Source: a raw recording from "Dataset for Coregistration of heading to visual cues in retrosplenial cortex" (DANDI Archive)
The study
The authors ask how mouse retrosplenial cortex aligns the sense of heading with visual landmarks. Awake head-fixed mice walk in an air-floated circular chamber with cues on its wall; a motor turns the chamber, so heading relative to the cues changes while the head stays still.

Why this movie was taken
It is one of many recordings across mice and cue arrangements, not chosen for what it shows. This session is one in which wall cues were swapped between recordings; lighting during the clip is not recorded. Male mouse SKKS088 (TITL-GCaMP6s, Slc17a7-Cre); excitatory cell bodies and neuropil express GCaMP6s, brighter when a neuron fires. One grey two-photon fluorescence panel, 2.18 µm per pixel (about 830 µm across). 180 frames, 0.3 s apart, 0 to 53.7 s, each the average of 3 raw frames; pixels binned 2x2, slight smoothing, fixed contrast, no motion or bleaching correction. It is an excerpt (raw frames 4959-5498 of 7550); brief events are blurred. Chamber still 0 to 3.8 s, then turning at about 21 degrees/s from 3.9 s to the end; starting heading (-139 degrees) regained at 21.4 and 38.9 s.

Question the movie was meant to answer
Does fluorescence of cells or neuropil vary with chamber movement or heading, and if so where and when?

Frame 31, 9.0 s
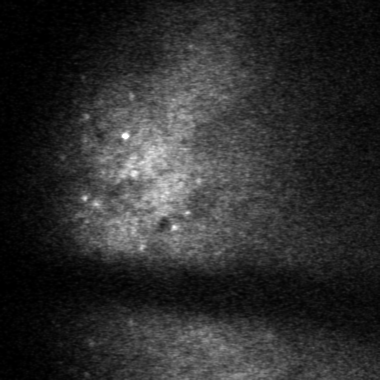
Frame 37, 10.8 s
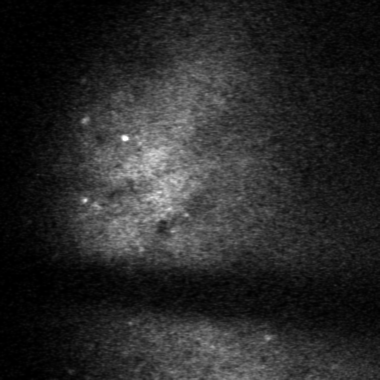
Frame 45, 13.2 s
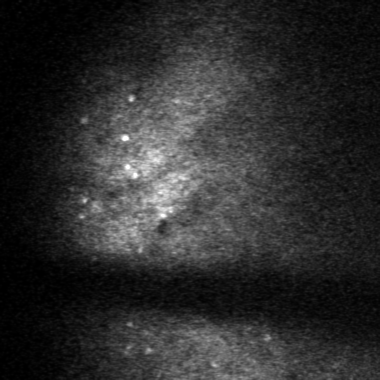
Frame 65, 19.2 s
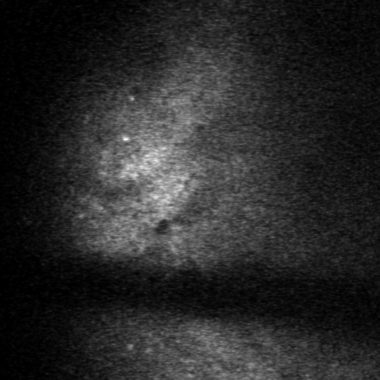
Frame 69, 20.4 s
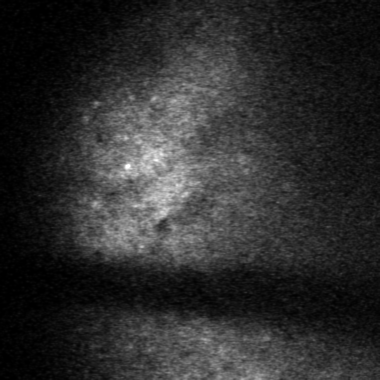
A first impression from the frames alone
One cell repeats its heading-locked burst on all three turns and is almost silent otherwise. Notes and sheets place this soma on at 8.4, 25.5 and 42.9 s, about 82-93 degrees into each turn, with a fade by about 180 degrees. The head is fixed, so a visual view of the wall, stepping-aided heading, or a landmark-anchored heading signal must carry it. A GCaMP6s delay means spiking probably began several degrees earlier than the visible onset. It was chosen as the most consistent of about 60 sites, so selection inflates the apparent strength, and three passes are few. Focus shifts are unlikely to recur at exactly this phase.

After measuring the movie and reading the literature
One compass-like cell repeats on every turn
One of 47 active brain cells lit up at nearly the same facing direction on each of three turns of a rotating room and stayed dark otherwise; this is the "heading cell" behaviour that the source study was built to describe.

The tests that would show what drives this cell (more turns, darkness, changed cues, reversed rotation, tracking of the mouse) cannot be run on these clips. What follows establishes a repeating response, not its cause.

Retrosplenial cortex contains neurons that fire when a mouse faces one direction relative to its surroundings. The first reader singled out one cell near a dark vessel that seemed to do this on all three turns. Measurement bears this out for 1 of 47 detected cells, with a correction about which one.

Two active cell bodies lie beyond the vessel, about 43 um apart. The one touching the vessel is the bright spot in frame 29; it fires strongly on turn 1, weakly and later on turn 2, again near the opposite heading, and not on turn 3. It is not tuned. The other, up and to the right, is the repeating cell. It turns on at 8.4, 25.4 and 42.7 s, with half-rise headings of -43.5, -47.1 and -49.1 degrees, a spread below one averaged frame. It is half faded 135-153 degrees into each turn. Outside a 110-degree window none of 128 frames exceeds three noise units. Timing repeats better than size: the third burst is twice as large.

Motion, focus and background do not explain it, and averaging or binning cannot create bursts at one phase, though the excerpt may hide turns on which the cell fails. Picking the best cell does not explain it either: its lap-to-lap correlation of 0.98 exceeds the best of 400 whole-population shuffles, 0.92.

Several results limit the claim. In the five other movies only 3 of 490 cells meet the strict criterion, none with a lap correlation above 0.47, and 11 of 490 pass p<0.01 where about five are expected. An overlapping recording of the same tissue shows no cell at this spot. Four of six other consistent cells prefer a similar angle, which hints at a shared cue, but the sector was chosen afterwards and the population mean is flat there. Wall view, floor, odour and habitual movement all follow chamber angle here, so the three sources the first reader listed are neither separable nor exhaustive.

The nearest paper is the source itself, which reports this phenomenon as a main result: about 14% of neurons heading-selective under motorised rotation, a single-cell example according to the Fig. 1G caption, shuffle controls, and classes separated by light and cue symmetry. This is a clean single example of a published response, with nothing new in kind.

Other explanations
1. Landmark-driven visual response (subclass of the best explanation), about 40%. For: 4 of the other 6 cells at p<0.05 prefer the -50 to 0 deg sector, against 7 of 40 remaining cells (binomial p 0.010 to 0.032), so one wall feature might drive several. Against: post hoc sector; the best two of these fire clearly on only two turns; the population mean of the other 46 cells shows no rise in B's window (0.68/0.65, 0.60/0.70, 0.68/0.70 inside/outside on turns 1-3).
2. Pure heading or alignment signal (subclass), about 45%. For: single field in each turn. Against: nothing specific, but a unique visual cue would give the same field.
3. Repeated movement, floor or odour mark, or motor noise at one chamber angle, about 12%. For: all are tied to chamber angle and no behaviour is available. Against: brain motion does not repeat across turns (-0.24, 0.43, -0.32) and does not correlate with B, an indirect proxy only.
4. Intrinsic rhythm of about 17.3 s, about 2%. Half-rise intervals are 17.28 and 17.29 s against a 17.5 s turn; constant speed makes this inseparable.
5. Focus, motion or neuropil artefact, <1%. A weak neuropil lap correlation (0.37-0.41) does exist, but its correlation with B is 0.15.
6. Chance selection of the best cell, <1%: 0.979 against a shuffled maximum of 0.92.

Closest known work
Nearest: PMC10082791 (opened). Same dataset, preparation and phenomenon, with more trials, deconvolution, light/dark and symmetric-cue tests. What is left as new: nothing in kind; only this one cell's timing over three turns in raw fluorescence.
PMC7064342 (opened): head-fixed mouse RSC neurons anchored to visual landmarks on a virtual linear track, with visual-motor integration; no heading, no rotating room.
PMC9770022 (opened): rat anterodorsal thalamic head-direction cells during rotation, preferred direction stabilised by visual landmarks; different area and species, and the head rotates.
PMC10932540 (abstract only): RSC and thalamic head-direction signals nearly synchronous; tetrodes.

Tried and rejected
A first shuffle run returned nothing and was rewritten with lap profiles. Cell A as the candidate: rejected. B in overlapping movie 535: not found. Motion, neuropil, whole-field brightness, duplicate frames and disc size as explanations: rejected. A population-wide event at B's heading: rejected (which printed these results before stopping on a formatting error; its strict count was rerun as). The per-cell shuffle p is limited by the few distinct shifts of three laps, so the familywise null is used.

